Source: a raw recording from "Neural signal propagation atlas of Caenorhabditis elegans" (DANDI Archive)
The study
The authors activate single head neurons of immobilized but awake C. elegans, one at a time, with a cell-sized two-photon spot while imaging calcium across the head. They ask how activity passes from each neuron to others and how this compares with the anatomical wiring.

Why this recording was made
It is one of many (113 wild-type-background animals, up to 40 min each, a stimulus about every 30 s) collected to map signal propagation; this excerpt was not chosen for its content. Young adult, strain AML462, with nuclear GCaMP6s (brighter when calcium rises) and the light-activated actuator GUR-3/PRDX-2 throughout the neurons. Left: fluorescence. Right: change from the first 8 s, orange up, blue down, saturating at +/-100%, each frame averaged with the one before. Small spots are neuronal nuclei. Two volumes/s, 0 to 59.01 s, 119 frames. The laser is aimed at M5 from 7.7 to 8.2 s; a ring marks its aim from 3 s before, red during the pulse. The last frame also carries a green ring there, which the caption does not explain. Each frame is a maximum projection of about 25 planes, so depth is lost. No motion or bleaching correction; movement gives paired orange and blue edges, and a flash only during the pulse may be artefact. Scale and orientation not recorded.

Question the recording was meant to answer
Does calcium change in the targeted neuron or in others around the stimulus, and if so where, when and in which direction?

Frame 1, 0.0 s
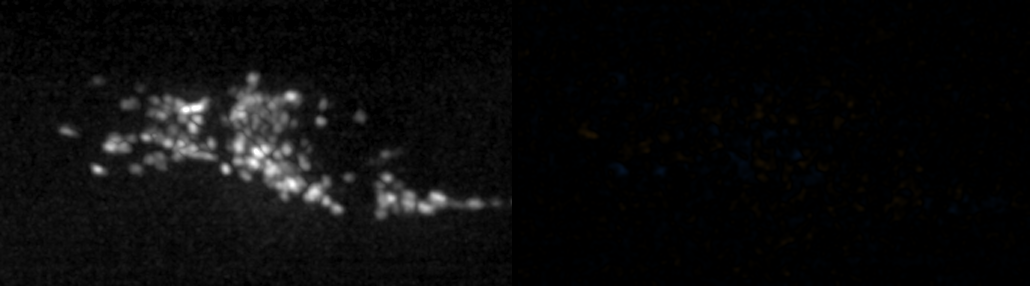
The system is the head nervous system of a living, immobilized worm, in which each bright spot is a neuron's nucleus carrying GCaMP6s. When a neuron depolarizes, voltage-gated channels let calcium in, and the nuclear signal follows, somewhat smoothed and delayed. The neurons influence one another through chemical synapses, gap junctions and released neuropeptides. The dense groups of nuclei are head ganglia; the dark gap between the two largest probably holds the nerve ring, where processes meet but few nuclei lie. The tapering file beyond the last cluster is probably the retrovesicular ganglion leading into the ventral cord, which would put the nose at the opposite end.

The experiment will drive M5, a motor neuron of the pharynx's terminal bulb, by light acting through GUR-3/PRDX-2. Pharyngeal neurons form a nearly separate circuit, with the RIP–I1 gap junctions as the known wired link to the rest, so any wider response would raise the question of its route.

For now the network is near its baseline: nuclei show only weak, scattered rises and falls, with no coherent group active. Differences in raw brightness between nuclei mix calcium with reporter expression and overlap in depth, so they do not rank activity.

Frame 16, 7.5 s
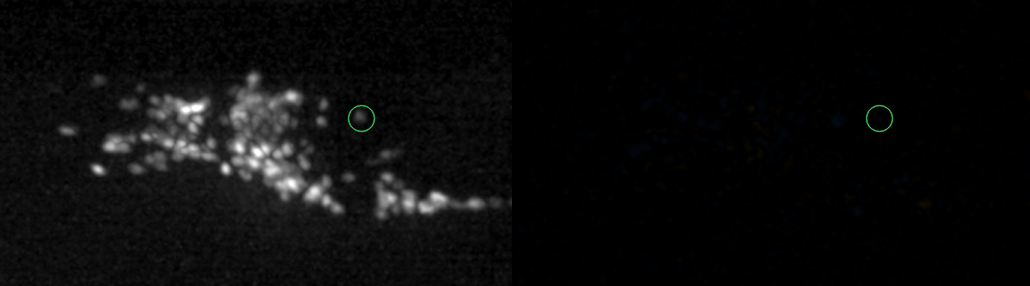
The network stays near rest through the whole pre-stimulus period, and M5 has not yet been driven, since the pulse comes just after this frame. The ringed nucleus stays dim and steady, with no sustained calcium rise before the light. It lies alone behind the large ganglia, where the pharynx's terminal bulb would be, which fits M5 and the nose direction proposed earlier.

Elsewhere, faint changes in the ganglia around the nerve ring come and go: a slight rise near 2.5 s has gone by 4 s, and a slight dip near 6 s is no larger. The weak changes at 0 s also fade within a second, so they were more likely noise or tiny movements than neuronal events. Because these seconds form the reference, small average change is expected, but a strong spontaneous transient should still have stood out. A quiet start makes later responses easier to recognize, though it does not show that neurons are silent; steady activity would be hidden.

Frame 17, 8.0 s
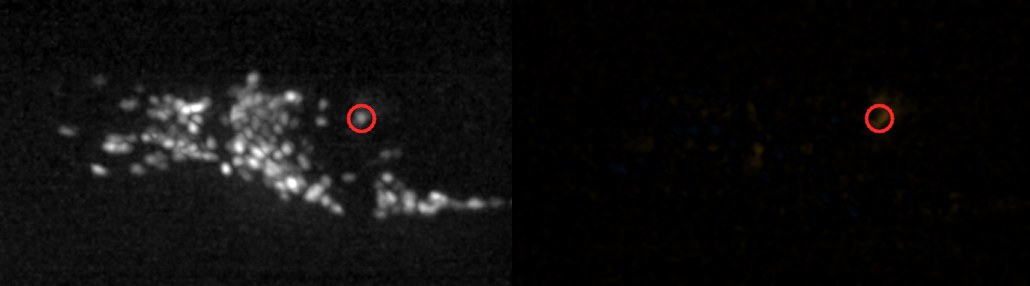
M5 is now receiving its light pulse, which should drive it through GUR-3, a gustatory-receptor relative, working with the peroxiredoxin PRDX-2. In other work this pair makes neurons depolarize in response to light or hydrogen peroxide, and the depolarization would then open voltage-gated calcium channels.

The targeted nucleus does brighten from its steady, dim baseline, but this is not yet secure evidence of calcium entry. The pulse began only about 0.3 s ago, early for slow GCaMP6s in a nucleus, and a faint haze also brightens beyond the nucleus, as would happen if the laser itself excited reporter or tissue fluorescence in the terminal bulb. A real response should outlast the pulse and stay confined to the cell.

Other neurons show no clear response. A weak rise in the ganglion behind the nerve ring is close to the earlier flicker, so spread from M5 cannot be claimed.

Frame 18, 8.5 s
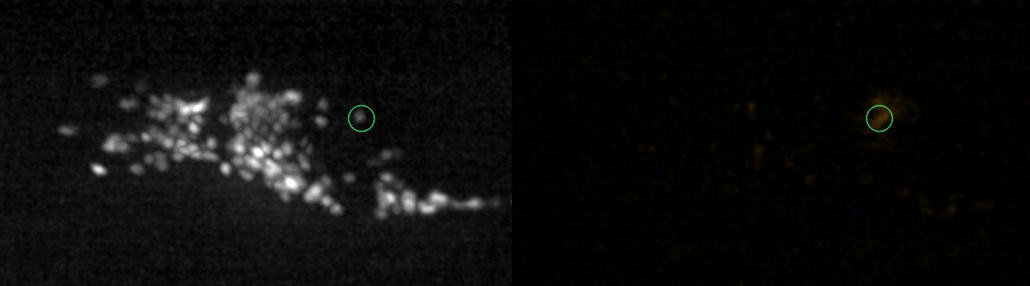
M5's early brightening is not holding now that the light is off, so it looks more like a flash excited by the laser than calcium entering the cell. The nucleus is dimmer than during the pulse, and although the change signal still covers it and the haze around it, that signal averages in the pulse frame and so cannot show persistence by itself. Calcium bound to GCaMP6s normally clears over a second or more, so a drop within half a second is too fast for most of the brightening to have been calcium. A small rise may remain underneath, and GUR-3-driven depolarization could still build, since this pathway can act slowly; the next seconds will separate these.

No other neuron has clearly joined. Faint changes in the ganglion behind the nerve ring and in the probable retrovesicular ganglion are no stronger than the pre-stimulus flicker, so there is no evidence yet that activity has left M5.

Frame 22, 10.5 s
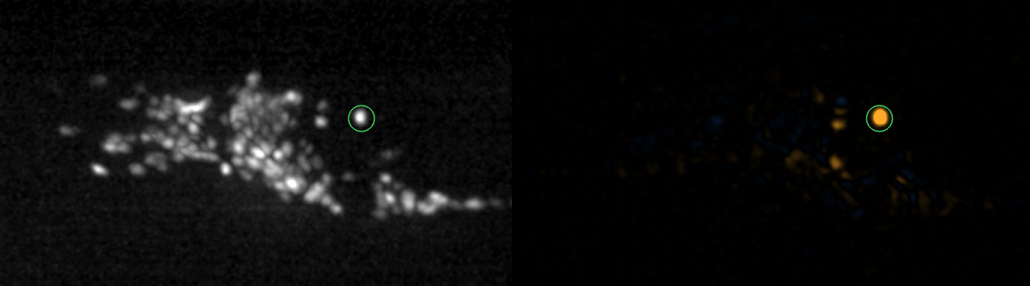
M5 is now truly activated: calcium builds in its nucleus after the light has gone. The laser flash is over by 8.5 s, when M5 is back at its pre-stimulus brightness. The rise then starts at 9.0 s, at about 70% above baseline, and reaches about fourfold above it by 10.5 s, confined to one compact nucleus. The first calcium is therefore visible about 1.3 s after the pulse began and under a second after it ended, a lag that fits slow GUR-3/PRDX-2 signalling followed by calcium-channel opening and delayed entry of calcium into the nucleus.

A second neuron, at the rear of the ganglion behind the nerve ring and ventral to M5, responds just as early. It is very dim at rest, so the change signal underplays it, but it too is up at 9.0 s and stands several times above its own baseline by 10 s, as one compact spot. M5 and this neuron rise in the same volume, so order cannot be read from them: fast coupling, stray light on the second cell's own GUR-3, or coincidence all remain possible. The dorsal nuclei nearest M5 also brighten weakly, but with dimming beside them, so tissue movement may contribute there.

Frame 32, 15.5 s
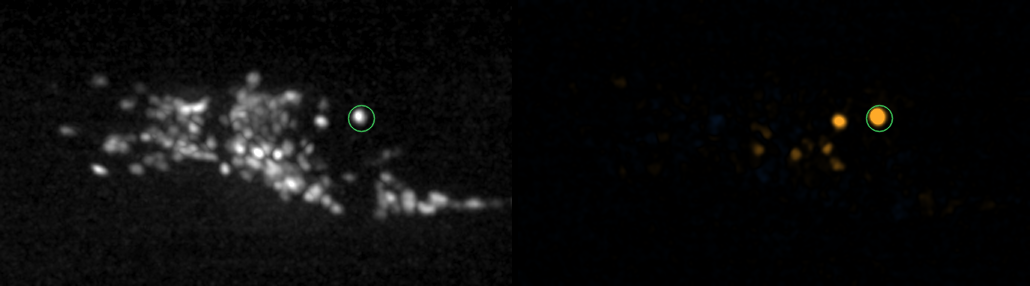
M5 stays strongly activated for more than seven seconds after its pulse, and two more neurons now build clear calcium responses while the ventral one subsides. M5 peaks near 12–12.5 s, nearly fivefold above rest, and then eases only a little; prolonged GUR-3 signalling or slow calcium clearance could hold it up.

The small nucleus just anterior to M5 ramps from a weak rise at 10.5 s to about triple its resting brightness by 15 s, as one compact spot without a dimming partner, so this is a true calcium rise. Its position could suit another terminal-bulb pharyngeal neuron, unconfirmed. Its slow climb after M5 fits drive through synapses, gap junctions or peptides, though stray light on its own GUR-3 remains possible.

The ventral neuron that rose together with M5 peaks at 11–11.5 s, more than fivefold above its dim baseline, and has lost over half of that by 15.5 s, so it is already clearing calcium while M5 holds. Just forward and dorsal of it, a small nucleus that had been quiet rises from about 14 s to well over double its baseline by 15.5 s, compact and without a dimming partner, so a later recruitment is likely. Other anterior rises sit among movement edges and stay tentative.

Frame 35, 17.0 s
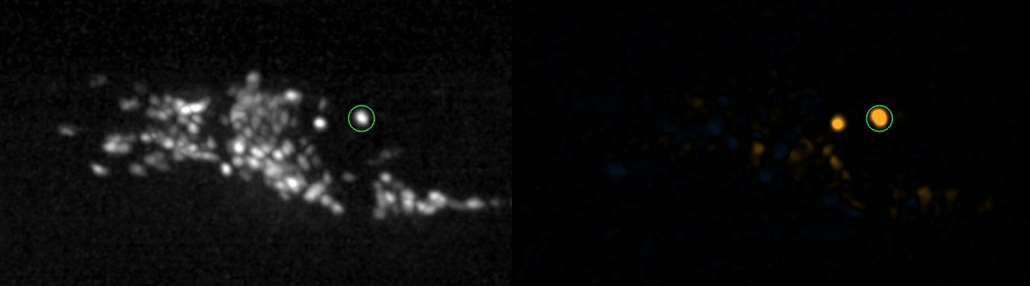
M5 and the nucleus just anterior to it keep strong, lasting calcium rises, while the weaker neurons farther forward are already falling. M5 is still at the top of the scale about nine seconds after its pulse. Its anterior neighbour weakens at 16–16.5 s and is bright again by 17 s. A fall and recovery this quick is faster than slow nuclear GCaMP6s usually allows, and both nuclei shift slightly, so movement through the imaging planes probably adds to it. The sustained elevation still points to calcium.

The small nucleus recruited from 14 s loses about two thirds of its rise between 15.5 and 17 s, and the ventral neuron that rose with M5 keeps declining but is still clearly above rest. Both responses are thus brief next to M5's, which fits transient drive or faster calcium removal in those cells. A faint rise strengthens in the probable retrovesicular ganglion over these same volumes, and an anterior ventral nucleus dims from 16.5 s. The first is gradual enough to suggest calcium; the second could be reduced activity or simple movement.

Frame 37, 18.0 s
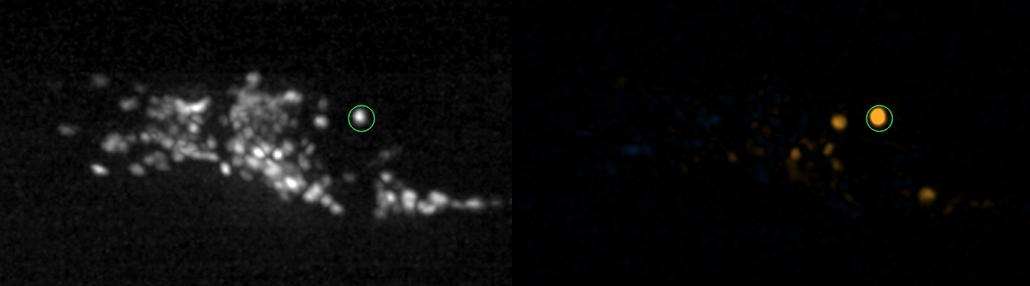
A neuron in the probable retrovesicular ganglion now shows a likely calcium rise, which began near 16 s, about eight seconds after M5's pulse. The faint signal there at 17 s doubles by 17.5–18 s into one compact nucleus with no dimming beside it, which movement explains less well than the scattered edges around it. M5 has no known direct wiring to this ganglion, but gene-expression maps predict that it signals to more than a hundred non-pharyngeal partners through neuropeptides (PMC7615469), so the delay could suit an indirect or peptide route. Ongoing spontaneous activity, perhaps in a motor or interneuron there, is just as plausible from a single trial.

M5 remains at the top of the change scale, though its raw signal looks slightly lower, perhaps the start of calcium clearance. Its anterior neighbour falls again but stays well above baseline; having dipped and recovered a second earlier, it may be moving in depth as well as losing calcium.

The anterior ventral nucleus recovers from its dimming by 18 s, which favours movement over inhibition for that dip. Behind the nerve ring, the small nucleus recruited from 14 s partly rebounds, while the ventral neuron stays above rest; both remain weaker than at their peaks.

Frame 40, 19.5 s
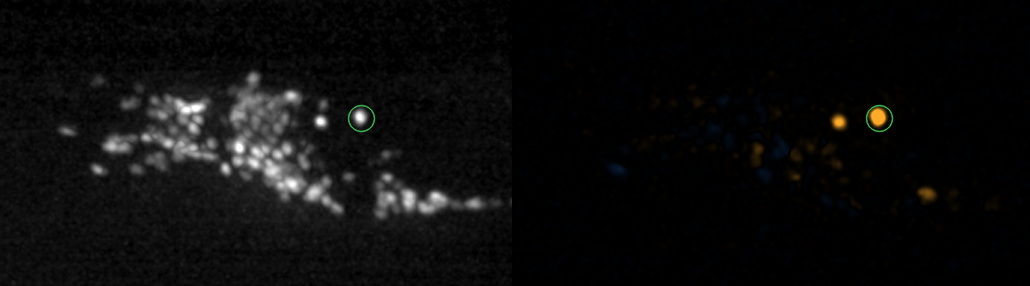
M5 and its anterior neighbour remain strongly active more than eleven seconds after the pulse, while the probable retrovesicular neuron holds its weaker rise. M5 is still at the top of the change scale, so the calcium clearance I suspected at 18 s remains unproven. Its neighbour strengthens again from 18.5 s. Two dips and recoveries within a few seconds suggest movement in depth over a lasting calcium elevation, although renewed drive is possible. The retrovesicular signal persists as one compact nucleus, which supports a calcium change over a brief shift, but does not link it to M5.

Near the nerve ring, a nucleus at the ventral front of the posterior ganglion brightens by 18.5 s and stays brighter. Its jump within one volume and the dimming beside it suggest displacement at least in part, so recruitment is uncertain. The foremost ventral nucleus dims again through 19.5 s; reduced calcium, perhaps through inhibition, is possible, but its earlier recovery and the surrounding movement leave this unresolved.

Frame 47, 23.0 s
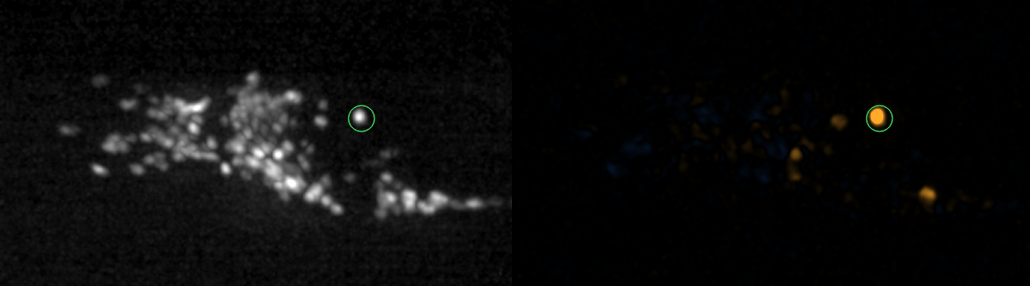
The neuron just anterior to M5 is now losing its calcium, while M5 stays strongly activated 15 s after its pulse. The neighbour is near its highest level until about 20.5 s, then falls unevenly to a moderate rise by 23 s. The overall decline fits calcium clearance from a nucleus, with drift in depth adding the brief dips. If M5 was driving this cell, the drive has waned despite M5's persistent calcium, perhaps through adaptation or reduced transmitter release; an independent response would also fit.

The ventral neuron that rose together with M5 has completed its transient, reaching rest by about 21.5–23 s, so its calcium is gone while M5's is still high. The probable retrovesicular neuron is near its peak, 70–90% above baseline and in one compact nucleus, making a lasting calcium change more convincing, with its cause still open.

In the posterior ganglion, the ventral front nucleus fades by 23 s in step with movement elsewhere. Another nucleus farther back, which has been creeping up since the pulse, is now roughly half again as bright as at rest. Dimming beside it means displacement may contribute, but a slow calcium rise is equally possible. The foremost ventral nucleus stays somewhat dimmer than at rest.

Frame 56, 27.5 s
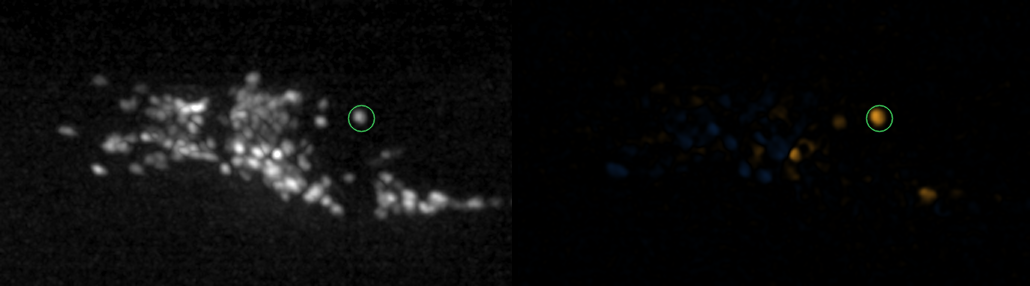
M5 is probably starting to clear its calcium, about 19 s after the pulse, though the tissue is also moving. Its change signal leaves the top of the scale by 27 s and falls further by 27.5 s, still well above baseline. Its raw signal, however, drops at 25 s, recovers at 26 s and drops again at 27 s, too fast for nuclear calcium alone. A nucleus in the anterior ganglion, beside the nerve ring, fades and recovers at the same moments, so shared movement in depth probably adds to M5's decline.

The neuron just anterior to M5 holds a weak residual rise, and the probable retrovesicular neuron weakens gradually, as if its calcium were also clearing. This falls roughly alongside M5, but one trial cannot link them.

Faint dimming spreads through both large ganglia by 27.5 s, with no matching steady loss across the nuclei as a whole, so movement explains it better than bleaching or inhibition. The rear nucleus of the posterior ganglion climbs step by step to 80–90% above rest. A ramp this gradual in one compact, round nucleus points to slow calcium build-up, with displacement adding the quick fluctuations on top.

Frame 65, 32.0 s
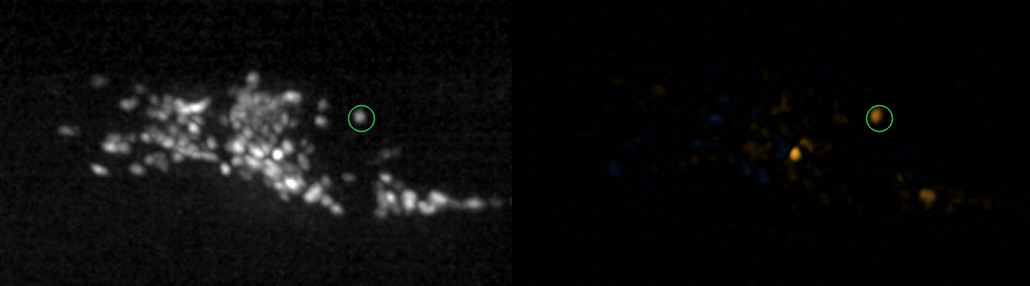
M5 is now clearing its calcium, about 24 s after its pulse, and this stretch helps separate that decline from movement. M5 rebounds to about threefold its resting brightness near 29 s and then falls to roughly twofold by 31–32 s. At 30.5 s the bright rear nucleus of the posterior ganglion, the probable retrovesicular neuron and the foremost ventral nucleus all dip sharply together and recover within about a second, as expected from a brief shift of the tissue. M5 does not share that dip, and it ends lower once the others have recovered, so M5 itself has probably lost calcium, as GUR-3 drive wanes and pumps remove it.

M5's anterior neighbour is almost back to baseline, while the probable retrovesicular neuron keeps a rise of about half its resting brightness.

The rear posterior nucleus returns each time to about double its resting brightness, so its lasting elevation is probably calcium. The foremost ventral nucleus's sharp dip is displacement; the milder dimming that remains between dips is unexplained. The broader dimming at 27.5 s largely lifts, arguing against bleaching as its main cause. No new neuron is convincingly recruited.

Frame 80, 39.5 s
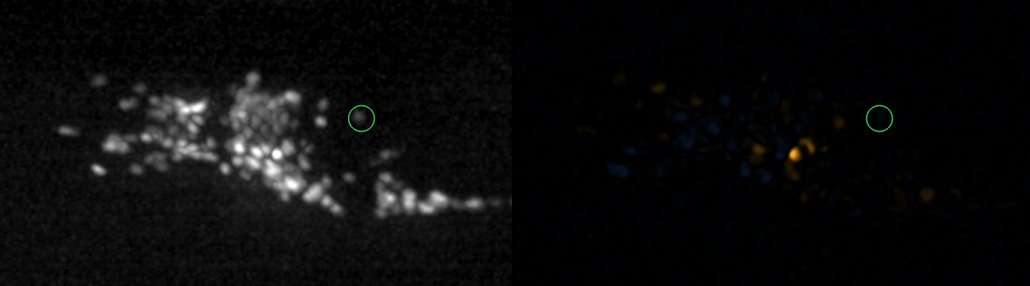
M5 has now completed its calcium transient, returning to about its pre-stimulus level roughly 30 s after the pulse. Its rise is still moderate at 33 s, weak by 34.5–36 s, and gone by 38–39.5 s, when the nucleus is again dim. The tissue keeps alternating between positions, but a ventral nucleus beside the nerve ring dims at 34.5 s and is bright again by 37 s while M5 continues to fall. This supports real calcium clearance: GUR-3 drive has probably ended, and pumps are emptying the cell. The return also argues against lasting laser damage that would have left calcium high.

The probable retrovesicular neuron fades more unevenly and keeps a weak rise at 39.5 s, outlasting M5, so any dependence on M5 would have to be indirect or prolonged. M5's anterior neighbour only flickers near baseline. The posterior ganglion's rear nucleus holds a plateau near double its resting brightness, which displacement alone would hardly keep so steady, so a sustained calcium elevation is likely, with no sign that it follows M5's decline. The foremost ventral nucleus stays mildly dimmed with brief recoveries. No new neuron is convincingly recruited.

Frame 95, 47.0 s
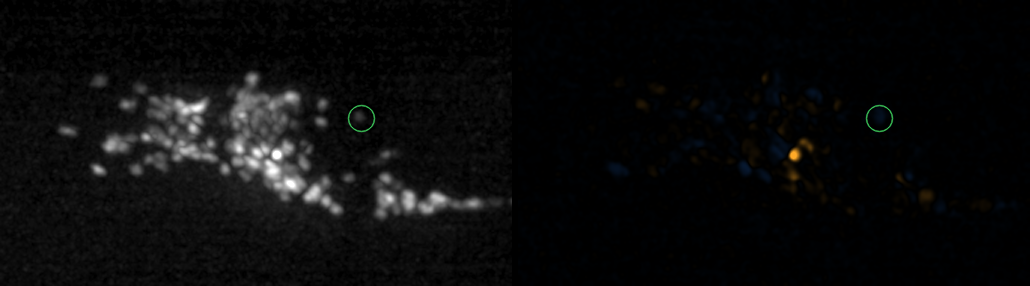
M5 stays at rest and falls well below its pre-stimulus level, so its single calcium transient has ended without a second one. From about 42 s its nucleus is some 40–50% dimmer than before the pulse, more than the muted change signal of so dim a cell suggests. The nuclei of the head as a whole keep their brightness, so general bleaching is not the cause. A true undershoot is possible, from continued calcium extrusion, reduced excitability after strong drive, or a resting calcium that was raised before the pulse; a depth shift or reporter bleached by the pulse itself could look the same.

The probable retrovesicular neuron brightens at 41 s, nearly vanishes at 43 s and returns weakly by 44.5–47 s. Such quick swings suggest movement over a small residual rise, and with M5 quiet they give no support for ongoing drive from it.

The posterior ganglion's rear nucleus stays near double its resting brightness as a compact spot even as the curved edge beside it weakens by 47 s, which favours a lasting, spontaneous calcium rise over displacement. The foremost ventral nucleus stays 20–45% below rest; lower calcium or a shift in depth would both fit. No new neuron is convincingly recruited.

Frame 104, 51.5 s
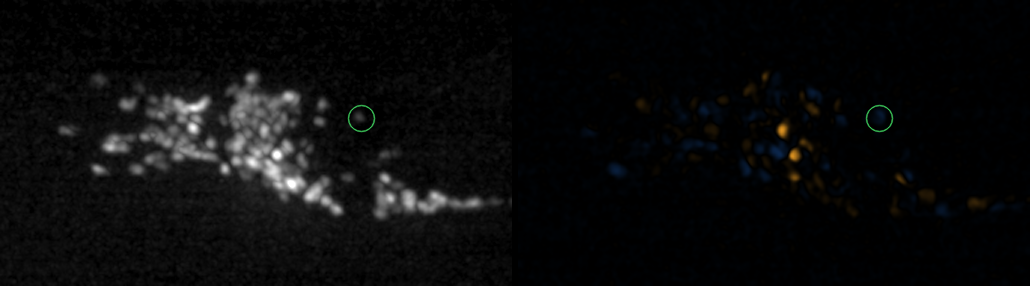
Another neuron in the posterior ganglion now probably raises its calcium, while M5 stays quiet. This nucleus lies just dorsal and slightly anterior to the bright rear nucleus. It is raised by 47.5–48.5 s and becomes a compact, strong spot at about three times its resting brightness by 51.5 s. A climb over about four seconds fits nuclear calcium better than a single shift, though dimming beside it means movement may contribute. Coming some 40 s after M5's pulse and well after M5 recovered, it is more likely spontaneous network activity or another input than spread from M5. With stimuli about every 30 s, an unmarked later stimulus elsewhere cannot be excluded.

The rear nucleus dips at 50 s and recovers by 51 s, too quickly for calcium alone, so depth movement still modulates its lasting elevation. The probable retrovesicular neuron fades and returns, and a nucleus farther back in its file brightens by about half, among paired bright and dim signals, again allowing movement. M5 stays at roughly half its pre-stimulus level without deepening further.

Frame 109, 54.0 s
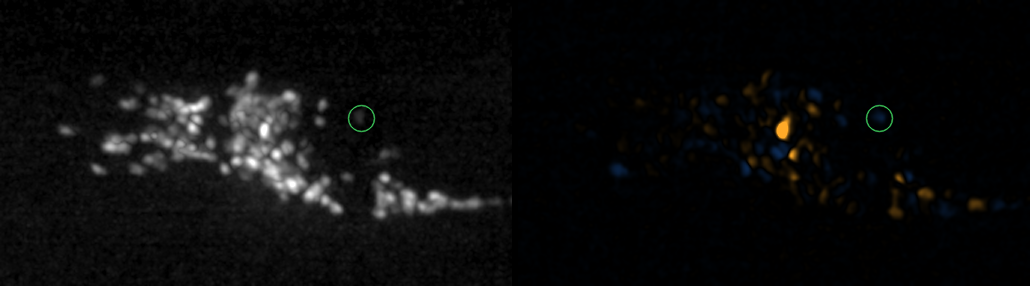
The neuron I picked out in the posterior ganglion is now strongly activated: calcium keeps building in its nucleus for the whole interval. The change signal climbs at every step, reaches the top of the scale around 52.5–53 s and fills the nucleus by 54 s, when its raw signal is about fivefold the resting level. The dimming beside it hardly deepens, so displacement cannot explain the growth and a true calcium rise is now convincing. A ramp over more than five seconds suggests sustained depolarization, probably spontaneous network activity. M5 is a poor candidate for the drive, since it stays more than half below its pre-stimulus level and shows no renewed rise.

The neighbouring rear nucleus does not join this rise. It holds its earlier elevation with quick dips, the latest at 54 s, too fast for calcium clearance alone, so depth movement still affects it. In the probable retrovesicular ganglion, several nuclei along the file brighten by roughly half or more between 52 and 54 s. Some lie next to dimming, which fits a shift, but the size of the rises leaves calcium open.

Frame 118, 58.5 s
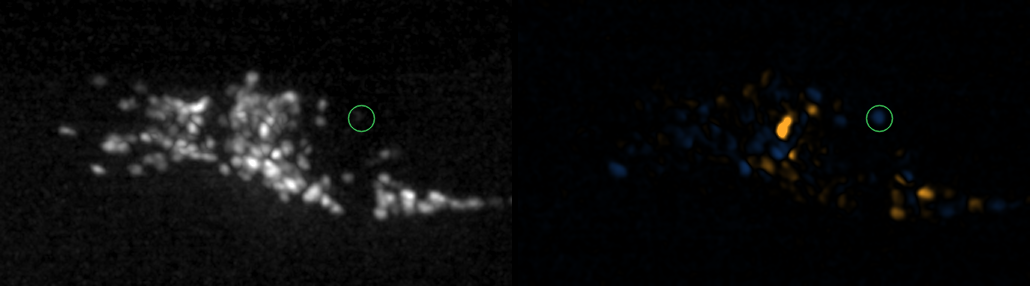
The neuron in the posterior ganglion has moved from building calcium to holding it. Its nucleus stays at or near the top of the change scale throughout, while its raw signal is brightest around 56 s and then eases slightly. Depolarization is therefore probably sustained with calcium entry and removal close to balance, although saturation could hide a slow decline.

The rear nucleus beside it keeps most of its elevation in the raw signal even as its change signal shrinks toward one edge, so a small sideways shift, more than calcium clearance, probably explains the shrinking. The two cells are not rising together.

M5 shows no renewed rise and sinks further, to about a third of its pre-stimulus brightness or less. Faint dimming also spreads through the anterior ganglion as a bright nucleus there fades from its 56–57 s level, so depth movement adds to it, but few other nuclei lose so much. Lowered calcium or a local loss of reporter in M5 therefore remains possible.

In the probable retrovesicular ganglion, the neuron that rose earlier, or one touching it, brightens again to about double its resting level by 56–57 s and remains raised. Its compact shape and persistence make a second calcium rise likely. Two other nuclei of the file rise with it, one beside a dimming neighbour, so movement may contribute there. Nothing ties these rises to M5.

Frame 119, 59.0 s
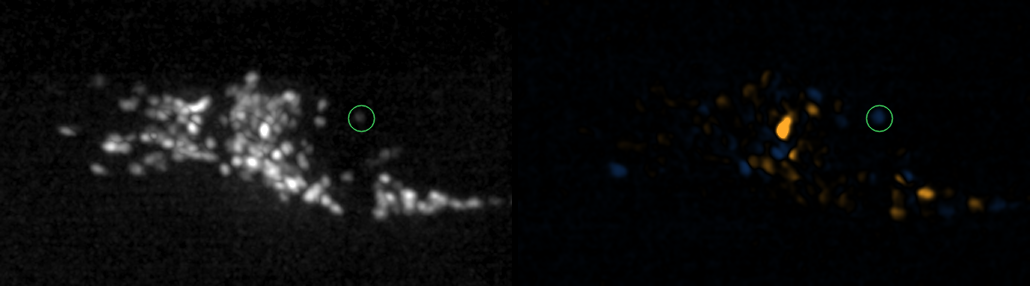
M5 ends the recording at rest, while the late-active neuron of the posterior ganglion still holds high calcium. In half a second, nuclei of both large ganglia brighten together and the faint dimming of the anterior ganglion largely lifts. A shift so fast and widely shared points to depth movement, not to inhibition or bleaching. The posterior neuron's brighter raw signal is therefore probably not fresh calcium entry, and the easing I noted after 56 s may also have been partly movement. M5's nucleus brightens slightly too but stays more than half below its pre-stimulus level, so movement does not account for all of its loss; whether the rest is lower calcium or lost reporter is open.

Across the recording, M5 made one slow calcium transient that outlasted its light by about 30 s. Two neurons are the best candidates for followers: the ventral one behind the nerve ring, which rose in the same volume as M5 and was quiet for the rest of the recording, and the nucleus just anterior to M5, which climbed more slowly. Stray light or coincidence is still possible for both. The retrovesicular rises and the late posterior activation cannot be tied to M5 from one trial.

